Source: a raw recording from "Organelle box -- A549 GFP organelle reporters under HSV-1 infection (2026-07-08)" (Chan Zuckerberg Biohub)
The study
Live A549 human lung adenocarcinoma cells, each well carrying one GFP-tagged organelle marker, are left uninfected or infected with mCherry-tagged herpes simplex virus 1 (HSV-1) at MOI 3 and imaged on a spinning-disk confocal every 3 h.

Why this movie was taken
It is one of 32 infected fields (wells B3, C3) filmed with this marker; 18 uninfected fields (wells A3, D3) are the control. It was not chosen for what it shows and may be uneventful. Four panels show one field: top left, GFP-tagged TOMM70 (mitochondrial outer membrane), maximum projection that may not span the cells' whole depth; top right, label-free phase, one plane; bottom left, the virus's mCherry, which fills infected cells, one plane; bottom right, Hoechst (DNA), one plane. Seven frames, at 0, 3, 6, 9, 12, 15 and 18 h after virus was added; 0.351 µm per pixel. Fluorescence is reduced in size, with gamma 0.7 and fixed contrast; the brightest parts can saturate. Bleaching, drift and focus are uncorrected. Cells can move, divide or detach unseen between frames. Fields of one well may overlap and are not independent replicates.

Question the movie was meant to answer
Do mitochondria, cell shape, viral mCherry and nuclear DNA stain change over 18 h after virus is added, and if so when and in which cells?

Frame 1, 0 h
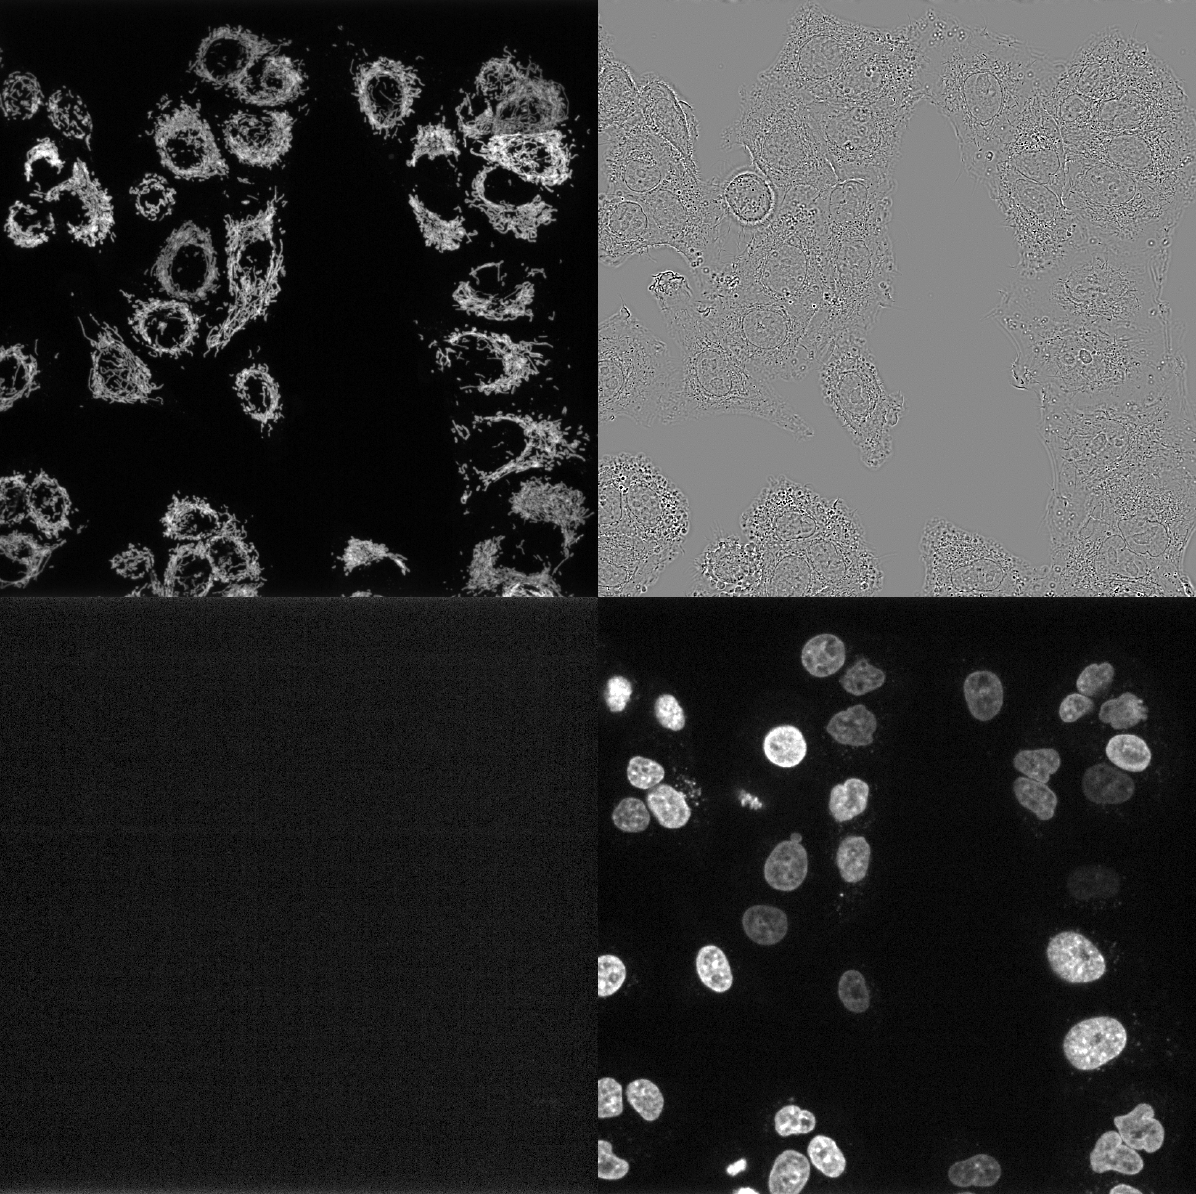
These A549 lung epithelial cells are growing in flat islands with open ground between them, and at the moment virus is added they look healthy and cycling. TOMM70, an import receptor on the mitochondrial outer membrane, outlines threadlike mitochondria that wrap the nucleus and thin out toward the cell edge; in several cells they lie mostly on one side of it. In other work, fusion, fission and transport along microtubules maintain such networks. Hoechst shows mostly smooth, oval interphase nuclei with dark patches that are probably nucleoli. Their brightness varies, perhaps with DNA content, dye uptake or height relative to the single plane. One rounded cell in the upper left island holds a compact, irregular chromatin clump, and another at the lower edge a dense bar; both are probably in mitosis, with mitochondria around the chromosomes.

HSV-1 is known to deliver its genome to the nucleus, express genes in waves, replicate DNA in nuclear compartments that push host chromatin aside, and reorganise the cytoskeleton and organelles. At MOI 3, about 95% of cells should receive virus if infection is random. No cell shows mCherry above background, as expected before viral genes are expressed, so this frame serves as each cell's own baseline.

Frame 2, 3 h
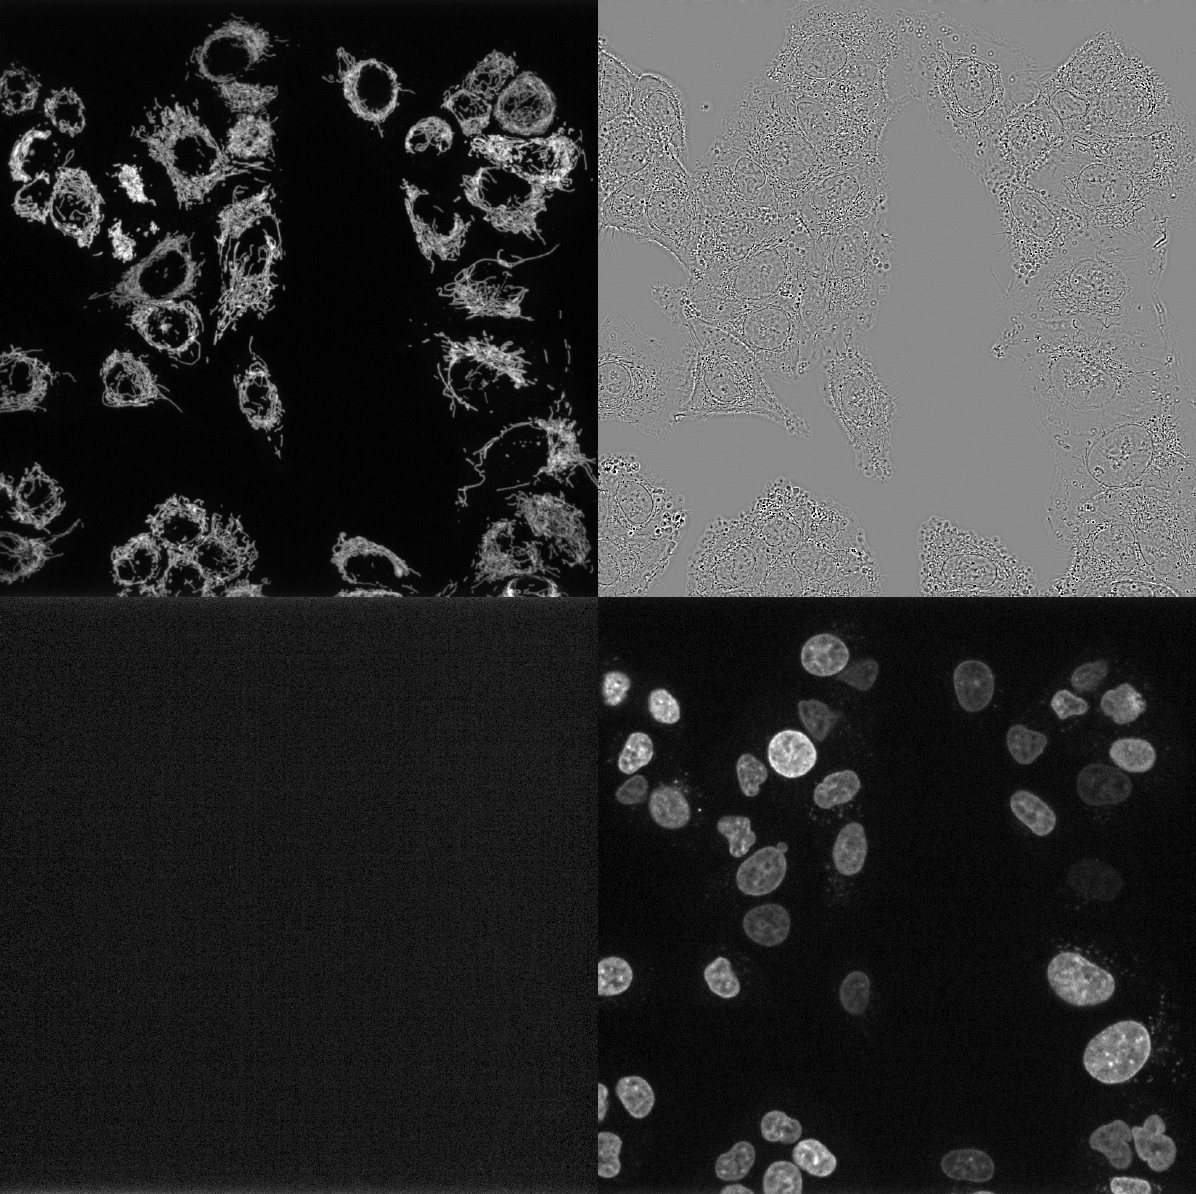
The cells are still behaving like an uninfected culture: division has continued, and no viral reporter is visible yet. The rounded mitotic cell in the upper left island has been replaced by two small, indented nuclei in flattened cytoplasm, almost certainly its daughters, whose mitochondria remain in dense, bright clusters beside the nuclei, probably not yet spread back into a network. At the lower edge, the dense chromatin bar has given way to an interphase nucleus ringed by mitochondria, so that cell has probably left mitosis too. In the right-hand island, two touching nuclei have moved apart.

Elsewhere TOMM70 still marks threadlike mitochondria, some extending long tubules, without widespread fragmentation or collapse. Many nuclei look dimmer and some are larger or more indented, but bleaching, dye redistribution or focus could explain the dimming. Absent mCherry does not rule out infection: entry and early viral transcription can precede detectable fluorescence, since the reporter must be expressed and mature.

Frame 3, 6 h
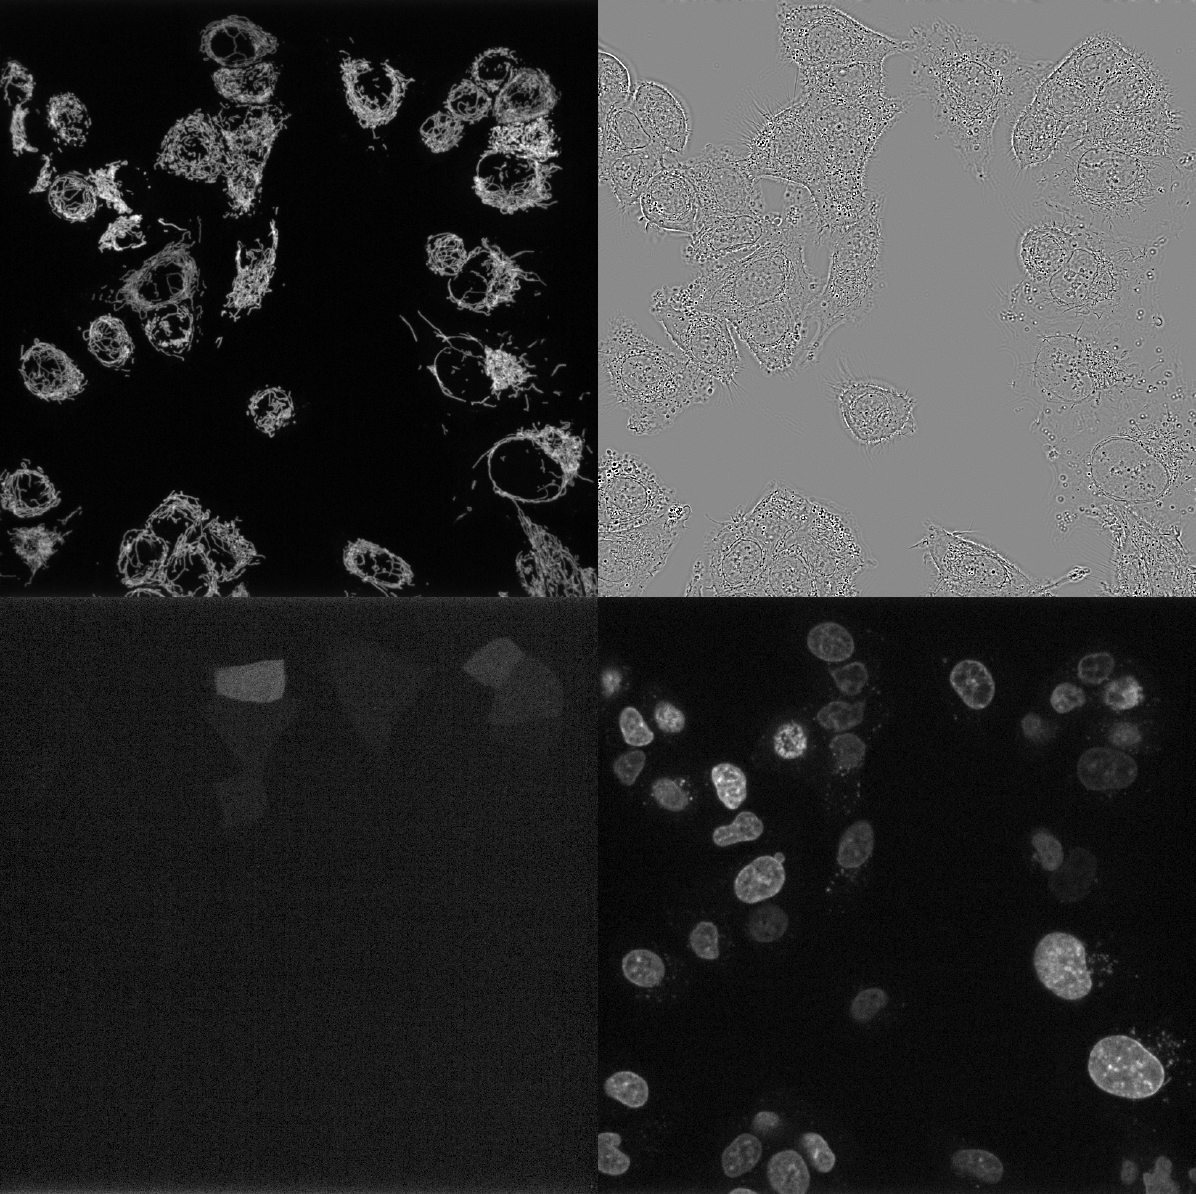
Viral gene expression has become detectable, but only in a minority of cells. mCherry now fills one cell clearly in the upper central island, two neighbours in the upper right island more weakly, and a few nearby cells faintly. Differences in viral dose, entry time or cell state probably explain this stagger; in other work, onset differed by more than 3 h between cells even at MOI 5 (PMC5671993). Several reporter-positive nuclei have larger, darker Hoechst-poor areas, clearest in the faintly positive cell between the islands. These may be early replication compartments, though nucleoli or focal plane could look the same.

The cell cycle has not stopped everywhere: beside the positive cells of the central island, a large round nucleus in an mCherry-negative cell has condensed into coarse granules, as in prophase.

Mitochondria remain threadlike, including in the brightest mCherry cell. In the large mCherry-negative right-hand cells, networks already lopsided at 3 h tighten into a cluster beside the nucleus, leaving thin tubules around it. The isolated central cell has shortened, leaving fine spikes that are probably retraction fibres. Early infection could precede the reporter, but normal remodelling remains possible. The recent daughters' mitochondria have started to spread.

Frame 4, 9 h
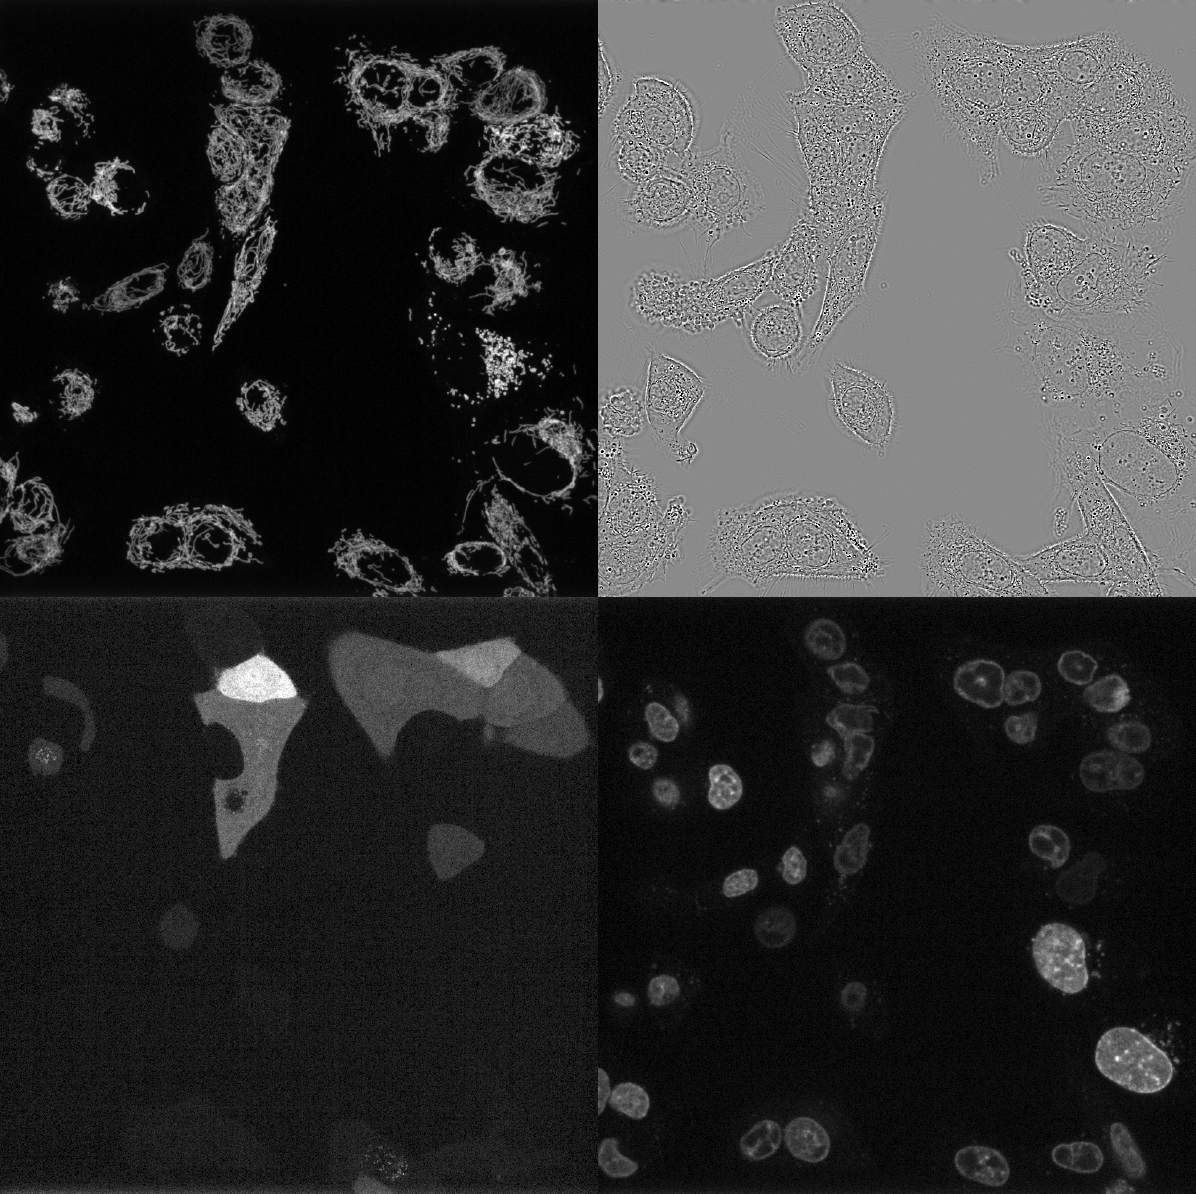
Viral expression has risen steeply, and infected neighbours may already be merging. At 6 h open ground separated the faintly positive cell between the islands from an mCherry-negative cell of the upper right island; their nuclei now touch inside one evenly bright mCherry area, and their mitochondrial rings meet. Movement followed by fusion best explains so exact a match, though coincident expression in overlapping cells is possible. The first positive cell is near saturation, and one of the paired right-hand cells has newly switched on. Several positive nuclei confine Hoechst mainly to a rim, which strengthens the case for replication compartments pushing host chromatin outward, though no viral protein marks them here.

In the central island, two small nuclei in mCherry-negative gaps replace the condensing nucleus, so that cell has probably divided beside strongly expressing neighbours.

Mitochondria do not follow mCherry level: the brightest cell keeps threads, whereas a large mCherry-negative right-hand cell, clustered at 6 h, has broken its network into dots and short pieces. Its nucleus remains large and Hoechst-bright, so this is probably fission under stress; early or abortive infection cannot be excluded. Left-hand cells, positive and negative, have narrowed or rounded and opened gaps, suggesting weakened adhesion.

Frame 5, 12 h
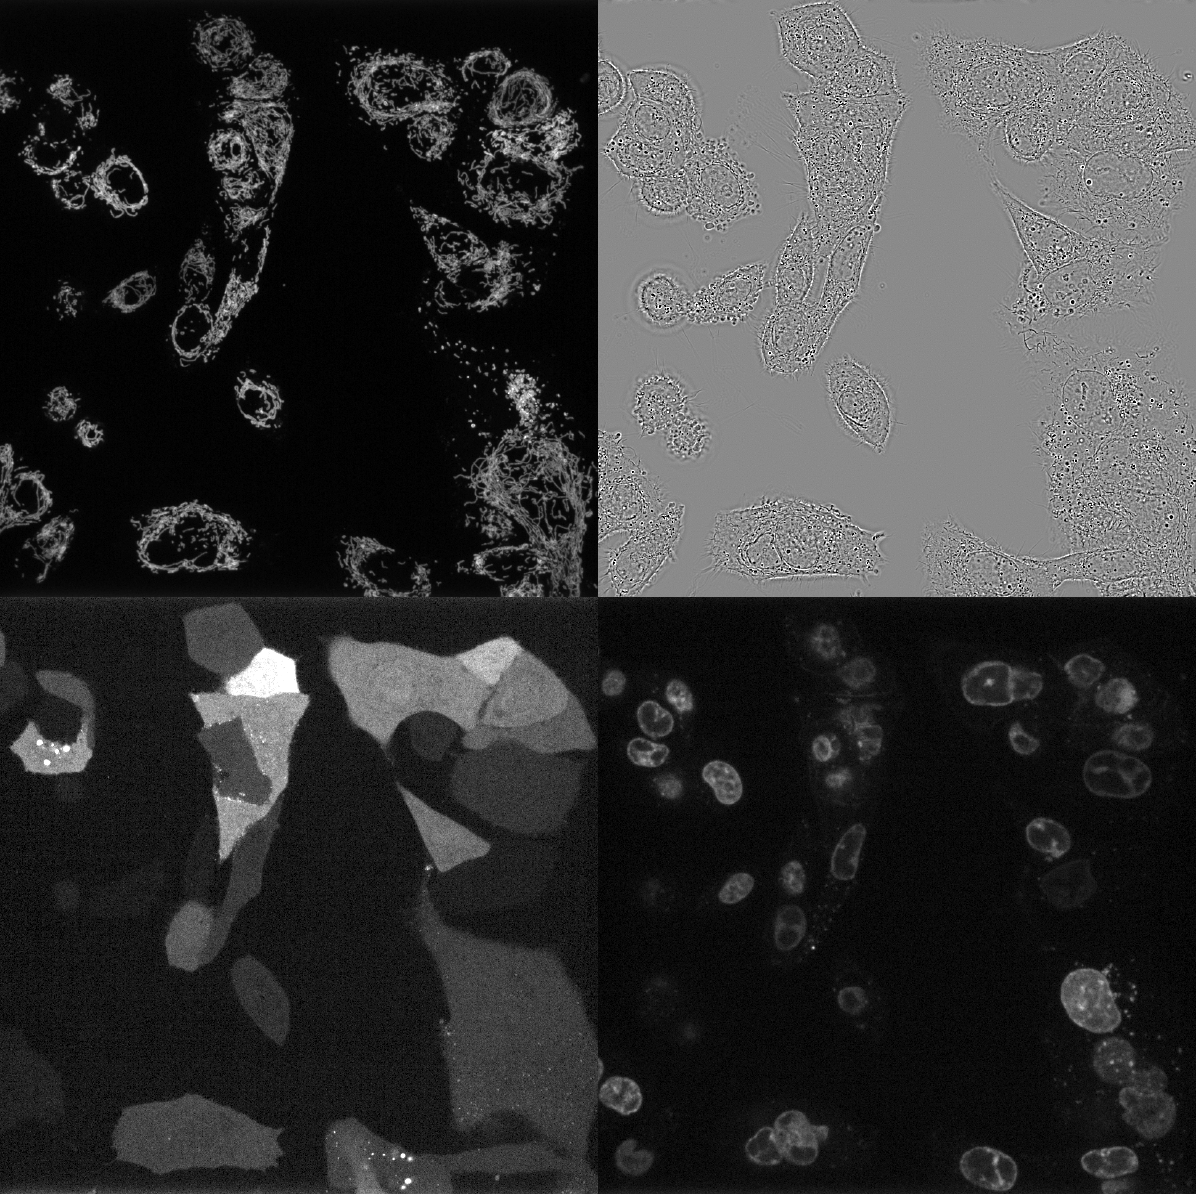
Viral gene expression has now reached most of the field. The top cell of the central island, the isolated central cell and the lower-edge cell, barely above background at 9 h, are now clearly positive, while the recently divided cell of the central island and the large right-hand area have newly switched on. Delayed onset or secondary spread could explain this late wave. More positive nuclei show rim-like Hoechst, fitting continued replication-compartment growth.

Fusion is becoming more likely. In the upper right, one mitochondrial ring now encloses both apposed nuclei. The large right-hand cell with fragmented mitochondria lies within a broad, even mCherry area, which makes early infection a likelier cause than the 9 h note allowed. The neighbouring giant nucleus is no longer recognisable; smaller, dimmer nuclei lie in its place, and long threads lie beside the dots. Multinucleate or overlapping cells would look similar.

In the lower-edge cell, shorter mitochondria encircle at least three overlapping nuclei, whereas an mCherry-negative left-hand cell also forms a perinuclear ring. mCherry puncta, fine in two cells at 9 h, are now larger and brighter, possibly lysosomal accumulation. One rounded cell that was faintly positive has re-spread while brightening, so rounding can reverse.

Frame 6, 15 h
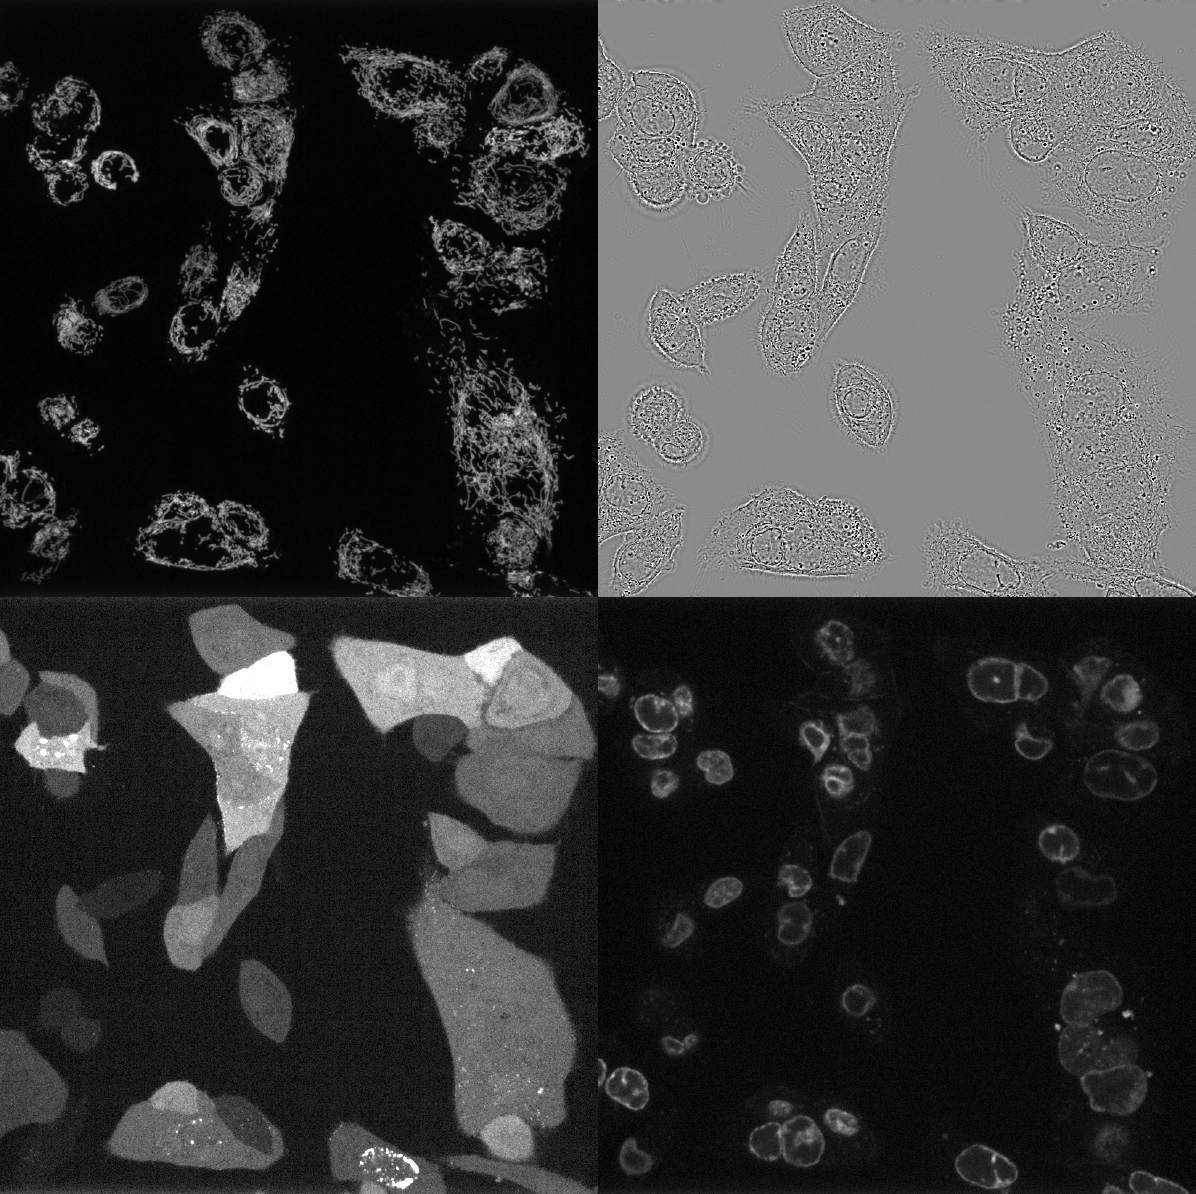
Infection is now nearly field-wide: almost every cell carries mCherry, including the left-hand spindle cells, the dim right-hand cells and, faintly, the rounded pair at lower left. One exception is the left-hand cell that ringed its nucleus at 12 h; still at background, it has contracted into a blebbed, rounded shape. More nuclei reduce Hoechst to a thin rim, sometimes crossed by a strand, consistent with replication compartments still expanding.

The large right-hand area has brightened evenly. Its remaining giant nucleus, bright until 12 h, has dimmed to match the nuclei stacked below it, and long TOMM70 threads extend through territory that held mostly dots. This strengthens the case for fusion, with mitochondria mixing and perhaps re-fusing; overlap is still possible, and the earlier fragmentation was evidently not terminal. In the central island, the low-mCherry territory, which holds two nuclei, has tripled to roughly three quarters of its neighbour's level, through its own expression or shared cytoplasm. At the lower edge, distinct mCherry levels instead reveal separate, overlapping cells.

Mitochondria form perinuclear rings in several positive cells but stay threadlike. Bright mCherry puncta have multiplied around one lower-edge nucleus, perhaps reporter accumulating in degradative vesicles.

